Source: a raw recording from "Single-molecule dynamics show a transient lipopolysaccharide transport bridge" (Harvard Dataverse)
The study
The authors use TIRF microscopy, which lights only the side of each cell next to the coverslip, to film bacteria (inferred to be live Escherichia coli) with one dye-labelled subunit of the machine (LptA, B, C, D or E). From general knowledge, these proteins carry LPS from the inner to the outer membrane.

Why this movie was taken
It is one of many recordings made to measure how long spots last, alongside faster tracking movies and treated cells. Here cells are untreated and no stimulus is recorded. Grey is LptC, the inner-membrane-anchored subunit; tag and exact dye are unknown. Cell outlines are not shown. The movie is one panel, a spot-rich 30.7 µm square from an 82 µm field, at 0.080 µm per pixel. It has 150 frames, 0.50 s apart (0 to 74.8 s), the start of a 200 s recording; exposure is unknown. Frames were lightly smoothed, with a static background subtracted and fixed contrast; the brightest objects saturate. There is no bleach or drift correction. Spots can also vanish by bleaching, blinking or leaving the lit zone; some may be dye stuck to the glass. Brightness and spot counts cannot be compared between movies.

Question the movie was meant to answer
How long does each LptC spot stay visible, and does it stay in place or move?

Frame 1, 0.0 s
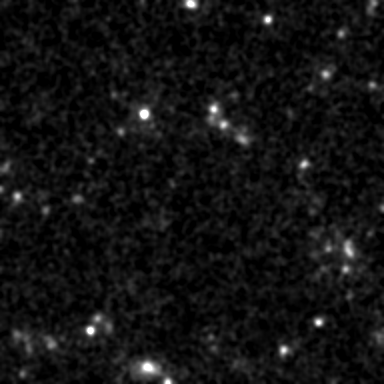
These bacteria, probably *E. coli*, build their outer surface by moving LPS from the inner membrane, where its synthesis is completed, to the outer membrane. In work on the purified machine, the ATPase LptB2 drives LptF and LptG to extract LPS and push it through a periplasmic bridge of LptC, LptA and the LptD domain, and LptD with LptE inserts it into the outer leaflet (PMC9972910). LptC is anchored by one transmembrane helix, so an unbridged LptC should diffuse in the inner membrane, while one joined through LptA to the slow-moving LptDE should be held nearly still; another inner-membrane protein, TolA, does become nearly immobile when a colicin links it to an outer-membrane protein (PMC5852019). How long each LptC spot persists in place could therefore report how long a bridge lasts, provided the dye outlives it.

At the start, labelled LptC appears as a few dozen sparse spots, some tight and bright, others faint or smeared. Several group within about 3 µm, such as the oblique row in the close-up and the cluster toward its lower corner, which would fit molecules sharing one cell or neighbouring cells. Tight spots are candidates for held LptC; smeared ones may be moving LptC, close neighbours or molecules out of focus. The saturated spots, and others that stand alone, may hold several dyes or be dye stuck to glass. One frame cannot show mobility or lifetime.

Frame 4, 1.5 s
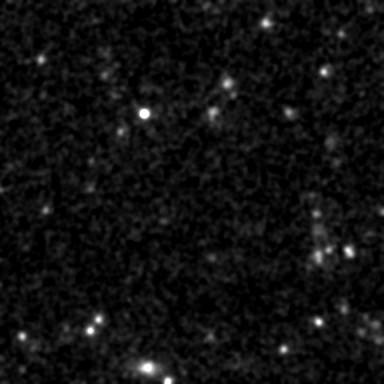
LptC is already showing two behaviours: some molecules stay put while others relocate or vanish within one or two frames. The close pair near the lower edge and several isolated spots hold position through all four frames, as expected if LptC is tethered through LptA to LptDE, though 1.5 s is too short to exclude dye on the glass, especially for the saturated spots.

In the oblique row, by contrast, the middle spot is gone by 0.5 s and the lower one fades by 1.0 s, while the upper one remains near its start. New spots, such as one above that row, appear by 1.5 s. Bleaching could explain losses but not arrivals, so LptC is probably also diffusing in the inner membrane or entering the lit zone, though blinking remains possible.

In the right-hand cluster, two spots persist while fainter neighbours rearrange over a few micrometres, suggesting held and mobile LptC in the same cell or adjacent cells. Half-second gaps make linking the mobile spots ambiguous.

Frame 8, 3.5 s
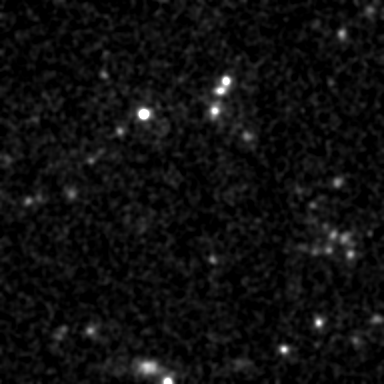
LptC spots are ending at different times, giving the first spread of lifetimes. Of the close pair near the lower edge, one partner disappears between 1.5 and 2.0 s, while the other holds position but is dimmer by 3.5 s. Several other stationary spots last through 2.5 s and are gone at 3.0 s. Abrupt loss fits a single LptC leaving a bridge and diffusing away, but single-dye bleaching would look the same. One spot right of the oblique row disappears at 2.0 s, returns to the same site at 2.5 s, then goes again, so blinking or brief defocus can split one stay into two.

In the oblique row, the upper spot brightens at 2.5 s, elongates at 3.0 s and resolves into two spots about 1 µm apart at 3.5 s. A mobile LptC probably overlapped a held one and then moved off, though a fresh arrival is possible. In the right-hand cluster, two sites stay occupied while fainter neighbours keep rearranging, strengthening the case for held and mobile populations.

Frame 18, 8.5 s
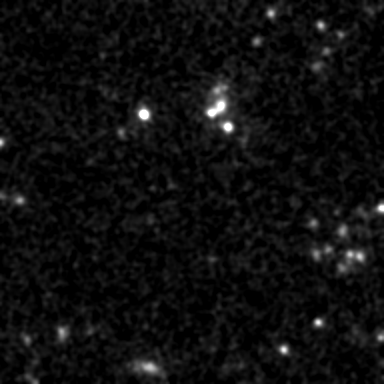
Moving LptC is beginning to trace out the cells that hold it. In the oblique row, three tight spots give way to faint smears by 4.5 s, sharpen into two bright spots at 6.0 s and become three in a new arrangement, plus a faint signal, by 8.5 s. Most positions visited so far fall along two parallel tracks about 0.9 µm apart, as expected for two rod-shaped cells lying side by side, and the two spots at 6.0 s lie one in each. LptC there is probably diffusing along each inner membrane rather than roaming through one cell; the smears probably record motion during the exposure, though defocus could also blur them. The upper site, which I had treated as holding LptC, is empty by 6.0 s, so any tethering there was brief.

Two sites in the right-hand cluster stay put across these 5 s while LptC moves around them, fitting LptC bridged to LptDE. Two isolated spots near the lower right are just as still, but hardly any other LptC appears within 2 µm of them, so dye stuck to bare glass is as likely as a bridge; the same holds for the steady saturated spot left of the row. Near the upper edge, one site is occupied at 6.0 s, empty at 7.0 and 7.5 s, and occupied again at 8.5 s: blinking or rebinding.

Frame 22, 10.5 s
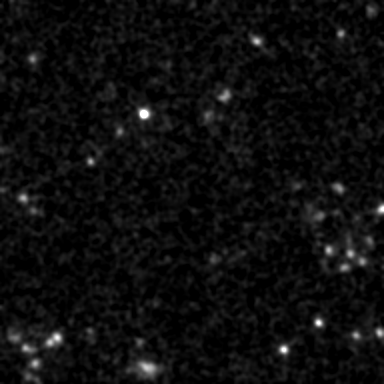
LptC in the two cells at the oblique row keeps rearranging, then loses most of its signal. An X-like group of spots at 9.0 s, spread over both cells, has thinned by 10.0 s to a few weaker ones, and by 10.5 s only two faint patches remain. Departure from the lit zone, defocus, blur from fast diffusion and bleaching are all possible. A lower LptC, just beyond the lower of the two cells and perhaps in a third, lasts from 8.5 to 10.0 s but shifts roughly 0.6 µm before vanishing, so persistence alone does not show a fixed bridge. It may be LptC slowed within LptB2FG but not anchored to LptDE.

Held LptC stands out more clearly: two sites in the right-hand cluster stay occupied throughout while their neighbours reshuffle. The isolated lower-right pair has not moved either, but still has no moving LptC around it. A faint spot below and left of the saturated one brightens to 10.5 s, but its site has flickered since the first frame and stands apart from other LptC, so blinking dye, possibly on the glass, fits better than a new capture.

In the lower-left group, an elongated signal at 10.0 s resolves into two spots by 10.5 s, probably two nearby LptC molecules.

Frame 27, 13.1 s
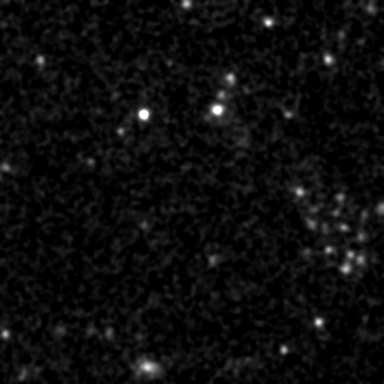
LptC in the oblique-row cells becomes visible again, which makes bleaching an unlikely sole cause of the loss at 10.5 s. Signals brighten by 11.0 s, blur into a smear at 12.0 s, and from 12.6 to 13.1 s three spots form a line about 2.8 µm long. The line crosses from the upper cell to the lower one, so it must hold separate molecules rather than one LptC running along a cell; each is probably diffusing within its own cell, with brief slowing.

LptC at the two lasting sites in the right-hand cluster stays put in every frame, as a bridge to LptDE would predict. A third site just below them empties after 10.5 s and refills by 12.0 s, through rebinding or blinking.

One of the isolated lower-right pair dims from 11.0 to 12.0 s, then recovers in place, so the dimming need not mean release. The bright spot at the right edge drops abruptly to a weaker signal at 12.6 s, perhaps one of several dyes bleaching.

The lower-left group loses most of its spots; one holds its site until 12.0 s, then vanishes.

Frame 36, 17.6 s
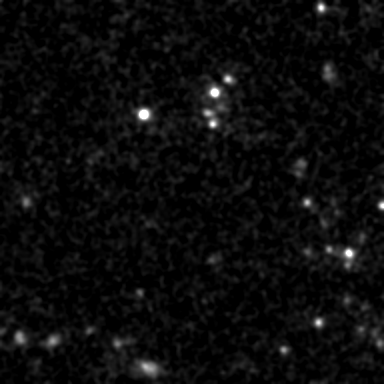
LptC in the upper of the two oblique-row cells changes pace: one molecule, or a close group, stops after roaming. A signal sharpens near the upper spot at 15.1 s, then LptC holds one site and brightens from 16.1 to 17.6 s, fitting capture into a bridge, though 1.5 s is too short to prove it. LptC in the lower cell drifts within about 0.5 µm until two spots lie there by 17.6 s, the second just beyond that cell. The upper site empties by 17.1 s and refills by 17.6 s, by exchange or blinking.

LptC at the two lasting cluster sites still does not move. One brightens sharply by 17.1 s, perhaps as a second LptC arrives, while the mobile neighbours thin out. One of the isolated lower-right pair settles at about 60% of its starting brightness and stays in place; loss of one of several dyes would fit, so it may not be a single LptC. Two other still spots, one beside the saturated spot and one near the upper right, held from 0 s, fade by about 14 s.

Above the cluster, one LptC signal is lost after 16.1 s and another sits about 1.4 µm away at 17.1 s, through diffusion or a different molecule.

The right-edge spot fades by 14.1 s but is bright again by 16.1 s, so my bleaching explanation for its earlier drop is doubtful; blinking, defocus or replacement fits better.

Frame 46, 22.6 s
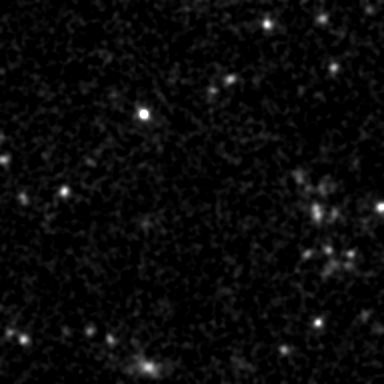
LptC in the upper oblique-row cell shows its possible capture ending. The bright site held since 16.1 s is empty by 18.6 s. A strong signal builds about 1.5 µm away over the same second, but it lies in the neighbouring lower cell, so it must be a different molecule, not the same LptC recaptured; release, bleaching or blinking could each have ended the first stay. The new signal stays within roughly 0.3 µm until 21.1 s, then is gone by 21.6 s. Another LptC in the upper cell shifts steadily toward the vacated site from 17.6 to 20.1 s, suggesting slow diffusion rather than a fixed bridge.

LptC remains at both lasting cluster sites. The one that brightened drops back between 19.1 and 20.1 s without emptying, as expected if two molecules briefly shared the spot and one left or bleached. Above them, mobile LptC fills a chain of faint signals from 20.1 s; one brightens in nearly the same place to 22.6 s, a candidate new capture.

The lower-right pair is still fixed. A faint lower-left spot also holds throughout, at the site where the brighter member of the close pair dimmed at 3.5 s, so it is probably what remained of a multi-dye spot rather than a fresh LptC.

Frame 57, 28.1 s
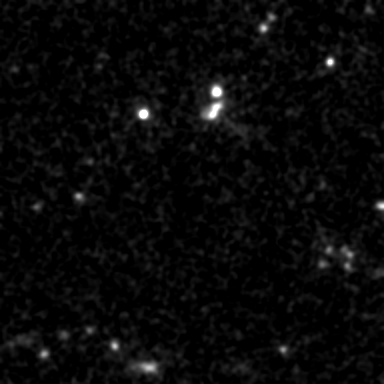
LptC in the oblique-row cells moves between brief stops, with one region of the upper cell revisited or held. Three molecules or groups appear at 23.6 s; the upper-right one is gone by 25.1 s, while the central signal stays within about 0.4 µm through most frames. At 27.1 s it dims within a compact V, and by 28.1 s two much brighter signals have formed, one in each of the two cells. The neighbouring saturated spot is unchanged, so extra LptC probably arrived in both, though unblinking or a local focus change could contribute.

One of the isolated lower-right pair, fixed for over 24 s, fades by 25.1 s and does not return by 28.1 s. Because almost no other LptC has passed near it, bleaching or detachment of stuck dye is more likely than release from a bridge. Its partner and the dim lower-left spot remain. So do both lasting cluster sites, where LptC also moves nearby, so stays within the cells already reach 28 s.

Above the cluster, the candidate capture weakens by 24.6 s, and LptC there keeps rearranging until almost none is visible at 28.1 s, favouring a brief stop over a lasting bridge.

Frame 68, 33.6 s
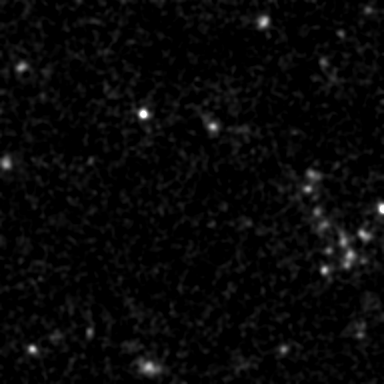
LptC in the oblique-row cells goes on exchanging between brief stops. The two very bright signals shift, then give way to one weaker main spot by 30.1 s, while three separate LptC signals stand out at 31.6 s across both cells. The upper-right one holds its site to 33.1 s, then both upper signals are gone by 33.6 s. Only a lower LptC remains, at a site just below the two cells first occupied at 32.6 s. The steady saturated spot argues against a field-wide focus change, but local defocus, diffusion and bleaching could all contribute.

Above the right-hand cluster, the near-absence of LptC at 28.1 s was temporary: weak, changing signals return from 30.1 s and form a chain about 4 µm long by 33.6 s, probably molecules moving along several cells.

LptC still occupies both lasting cluster sites, though one is dimmer, extending these candidate bridge stays to about 33 s. The lower-right survivor and the dim lower-left spot also stay fixed, but outside the areas where LptC moves, so they are weaker evidence for bridges. Below the cluster, a faint new LptC keeps its site from 29.1 s, a possible capture.

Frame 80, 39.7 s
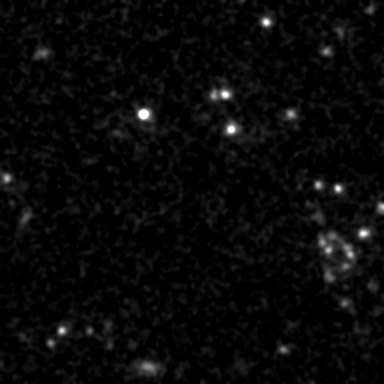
LptC in the oblique-row cells recovers from the near-loss at 33.6 s and again moves between short holds, so that dimming was not permanent bleaching of the whole group. LptC in the lower of the paired cells holds a site from 35.6 to 37.7 s and is gone by 38.7 s, when another appears about 1.5 µm along the same cell, through relocation or exchange. A LptC below the pair, probably in a third cell, stays within about 0.3 µm from 36.6 to 39.7 s, a candidate capture.

Above the right-hand cluster, the LptC chain almost disappears by 37.7 s, then two weak signals return and sharpen as a pair about 1.6 µm apart at 39.7 s, probably mobile molecules slowing. In the cluster, the ring-like grouping is probably a passing arrangement of several molecules; it is too wide for one typical *E. coli* cell.

LptC at both lasting cluster sites remains fixed to nearly 40 s, with other LptC moving around it. The lower-right survivor and the dim lower-left spot persist too, but isolated, as stuck dye would be. Wherever they sit, such long signals show that some dyes bleach slowly enough that bleaching need not explain every short stay.

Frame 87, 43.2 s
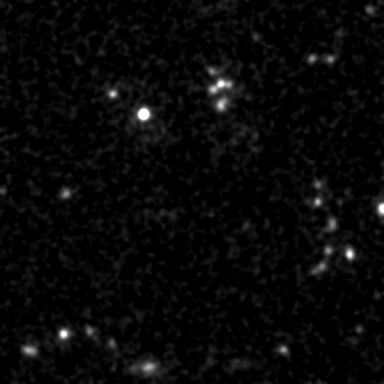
LptC below the paired oblique-row cells ends another short hold. It keeps its site until 40.7 s, blurs and shifts slightly by 41.2 s, and is gone by 42.2 s, a stay of 4 to 5 s. Release from a bridge is plausible because the blurred step suggests motion rather than simple bleaching. Its neighbours in the paired cells blur away at 40.2 s. By 42.2 s LptC is packed into one compact signal, which spreads into four or five spots over about 2.7 µm by 43.2 s, probably several mobile molecules in both cells. One dim, still spot switches on at 42.7 s, about 1 µm beyond the end of the upper cell.

Above the right-hand cluster, one LptC of the pair moves off or goes dark by 40.7 s, while its partner holds its site throughout. Another LptC settles about 1.3 µm away from 42.2 s, a possible new capture. In the line of cells near the upper right edge, LptC takes up a fixed site from 41.2 s, another candidate.

In the cluster, the ring breaks up by 40.7 s, confirming a passing arrangement, yet both lasting sites stay occupied to about 43 s, as do the isolated lower-right survivor and dim lower-left spot.

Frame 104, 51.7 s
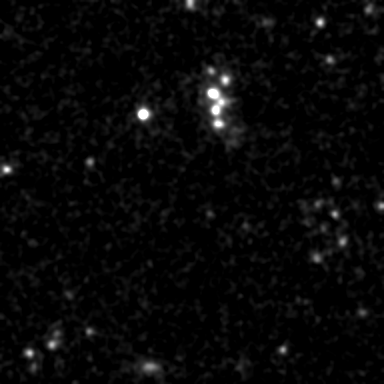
LptC in the oblique-row cells swings between crowding and dispersal. Four bright LptC spots at 44.7 s give way to one compact signal in the lower cell by 46.2 s, which almost fades at 47.2 s, then recovers brighter at 48.7 s. By 51.7 s separate spots occupy both paired cells and the one below them. The steady saturated spot and the recovery point to mobile LptC gathering, spreading and re-entering the lit zone, though blinking or local defocus may contribute. The dim spot switched on at 42.7 s keeps its site for 9 s, but it lies about 1 µm beyond any track of moving LptC, so stuck dye fits at least as well as a bridge.

In the right-hand cluster, both long-held sites empty within about half a second of each other, one by 47.2 s and the other by 47.7 s. These 47 s stays are the strongest bridge candidates so far because they end among moving LptC; release or bleaching could end either. Another LptC, about 3 µm away, holds its own site from 45.2 s. Above the cluster, the pair's lasting partner and its neighbour are both gone by 45.2 s, so those holds were brief.

Near the upper right edge, LptC still holds the site taken at 41.2 s. The isolated lower-right survivor and dim lower-left spot remain, now near 52 s.

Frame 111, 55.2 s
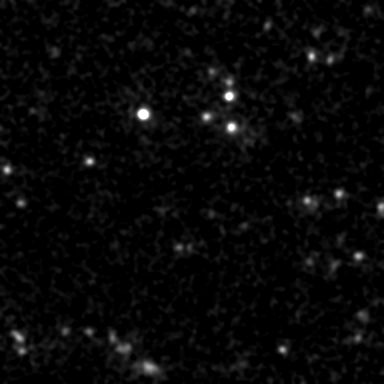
LptC in the oblique-row cells shifts from crowded motion to slower, separate molecules. Six spots rearrange and merge into two very bright signals by 53.2 s, one in each paired cell. These have broken up by 54.2 s, leaving well-spaced spots that suggest passing mobile LptC rather than a stable cluster. One LptC in the lower cell then stays within about 0.2 µm from 53.2 to 55.2 s, a new candidate capture. A LptC below the pair dims and reappears about 0.4 µm away, so it is more likely slowed than bridged. The dim spot beyond the upper cell keeps its site, now for about 12 s, but no LptC moves to or from it, as expected for stuck dye.

In the right-hand cluster, the LptC held since 45.2 s weakens at 54.2 s and its site is empty by 54.7 s, a stay of about 9 s ended by release or bleaching. Another LptC holds a site more than 2 µm away from 54.2 s, more likely a different molecule than a recapture.

Near the upper right edge, LptC at the site taken at 41.2 s has now held for 14 s among moving LptC. The isolated lower-right survivor and dim lower-left spot remain fixed to about 55 s.

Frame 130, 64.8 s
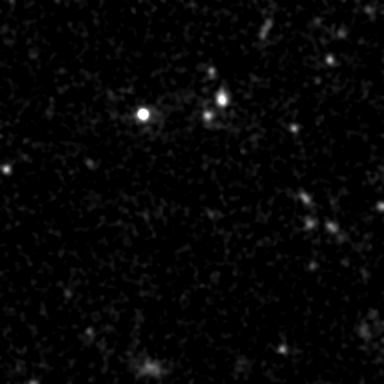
LptC in the oblique-row cells thins out and then regroups. In the lower cell, the leftmost site is occupied to 58.2 s; by 60.2 s the main signal lies about 1 µm away but in the upper cell, so it is not the same LptC moved. The leftmost site is filled again by 61.7 s and, apart from a gap at 64.3 s, to 64.8 s. Rebinding or exchange fits better than one continuous bridge, though blinking could open the gaps. The elongated bright signal at 64.8 s is probably two overlapping molecules. The dim spot beyond the upper cell keeps its site for 22 s, still apart from all moving LptC, so I read it as probable stuck dye.

In the right-hand cluster, the replacement LptC has left its site by 56.7 s, so that hold was brief. Two bright signals appear side by side at 59.2 s, fade after 60.2 s, and one site is bright again from 63.3 to 64.3 s before three spots lie there at 64.8 s, which suggests mobile LptC with reuse of a stopping place.

Near the upper right edge, LptC at the site taken at 41.2 s has held for about 23 s among moving neighbours. The isolated lower-right survivor and dim lower-left spot remain fixed to about 65 s. The spot below and left of the saturated one fades by 60.2 s and is faintly back at 64.8 s, so its dimming is not clean release.

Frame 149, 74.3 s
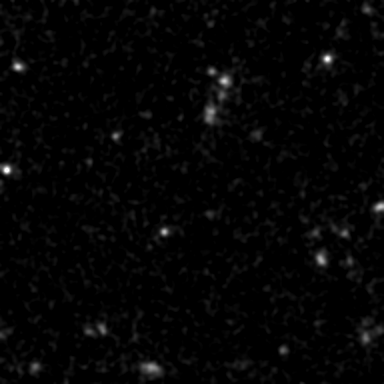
The brightest, stillest signal, the saturated spot beside the oblique-row cells, ends in steps: it drops by about a third near 66 s, holds, then loses most of the rest abruptly at 70.3 s, without moving first and leaving only a faint residue. Bleaching or detachment of several dyes stuck to the glass fits best, because no LptC has moved within 2 µm of it.

LptC in the neighbouring cells still reshuffles: five or six spots at 66.3 s thin to one bright one at 67.8 s, become three very bright ones by 72.8 s, two in the lower cell and one in the upper, then blur by 74.3 s. The leftmost site in the lower cell nearly empties at 67.8 s and refills by 71.3 s, favouring repeated stops or exchange. The dim spot beyond the upper cell stays put, now for about 32 s.

In the right-hand cluster, LptC reoccupies one of the two sites vacated near 47 s, most firmly from 69.8 to 72.8 s, as expected if a fixed LptDE is used again, though chance or blinking is possible.

Two still spots are new on the left side: one at 71.3 s at the end of a cell that LptC has visited, a possible capture, and one at 69.8 s on apparently bare glass. A third, at the left edge, has held since 51.7 s. The lower-right survivor and dim lower-left spot last to about 74 s.

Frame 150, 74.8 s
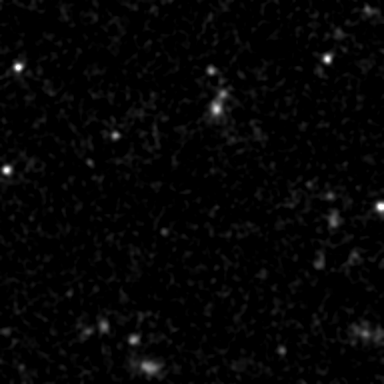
LptC ends the clip still split between mobile and still signals. In the oblique-row cells, the bright upper spot and elongated lower signal of 74.3 s give way to one bright spot in the lower cell, about 0.7 µm from the lower one, so LptC there is probably still diffusing between brief stops. The dim spot beyond the upper cell stays put, now for about 32 s.

In the right-hand cluster, spots change places and the brightest fades, again favouring mobile LptC. An isolated spot nearer the middle, away from any cell, dims sharply without shifting, as blinking or bleaching of stuck dye would look. A new LptC appears near the lower edge, too recently to call a capture.

The lower-right survivor and the dim lower-left spot outlast the clip, and three still spots on the left side keep their sites, one of them for 23 s. Visible stays therefore range from a single frame to at least 75 s. The very longest stand apart from moving LptC and are probably dye on the glass. The best candidates for bridges to LptDE are shorter stays inside cells, up to about 47 s, but without a bleaching control even these cannot be read directly as bridge lifetimes.

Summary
LptC helps carry LPS from the inner membrane to the outer membrane. In other work, LptB2FG extracts LPS and feeds it through a bridge of LptC, LptA and LptD (PMC9972910). Unbridged LptC should diffuse, while LptC joined to LptDE should be nearly still.

Both behaviours appear here. Taken together, the positions visited by moving LptC draw the cells. The oblique row is not one cell but two side by side, each nearly 3 µm long with axes about 0.9 µm apart, and at least one more below; the right-hand cluster is a packed group of cells. In these, LptC regroups throughout: the row nearly fades at 10.5 s, brightens at 28.1 s and is still shifting at 74.8 s, with brief holds of about 1 to 5 s.

Longer holds inside cells are fewer. Two right-cluster sites keep LptC for about 47 s, then both empty between 46.7 and 47.7 s. One near the upper right edge holds from 41.2 s for at least 24 s, and one at the left edge from 51.7 s to the end.

Other still spots lie where almost no LptC moves: the lower-right pair, the dim lower-left spot, the saturated spot, which ends in steps by 70.3 s, and the dim spot beyond the upper row cell, present from 42.7 s. These are probably dye on the glass.

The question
LptC spots stay visible from one frame to at least 75 s. Some keep within about 0.1 to 0.2 µm; others shift by 0.4 to 1.5 µm between brief stops, and many linkages are ambiguous at 0.5 s spacing. Every stay above 60 s belongs to a spot apart from moving LptC, whereas the longest stay among moving LptC is about 47 s. Two companion LptC recordings look similar: their spots lasting over 45 s also have few or no moving neighbours.

The movie answers only partly. Mixed mobility is clear, but bridge lifetimes are not: bleaching, blinking and loss from the lit zone shorten stays (visible spots fall from about 36 to 23 per frame), refilling can mimic one long stay, and stuck dye would add false long ones. A cell with almost no label could still hide under an isolated spot.

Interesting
LptC returns to old sites. A cluster site vacated near 47 s is occupied again from 69.8 to 72.8 s, and another is bright at 59.2 to 60.2 s and 63.3 to 64.3 s. Fixed LptDE may be reused as a dock, though chance overlap, blinking or a sticky patch could do this. Low to moderate confidence. Two-colour imaging with LptD and LptA depletion would test it.

The oblique-row cells repeatedly regain bright LptC while other areas stay sparse. Unlit membrane may resupply mobile LptC, or these cells may carry more label. Recovery is clear; its cause is uncertain. Cell outlines, molecule counts and photobleaching recovery would help.

A broad, haloed signal near the lower edge persists throughout while losing close to half its brightness. It could be clustered LptC, an out-of-focus cell or aggregated dye bleaching. Low confidence that it is a functional cluster. Bleach-step counting, a membrane stain and unlabelled-strain controls would separate these.

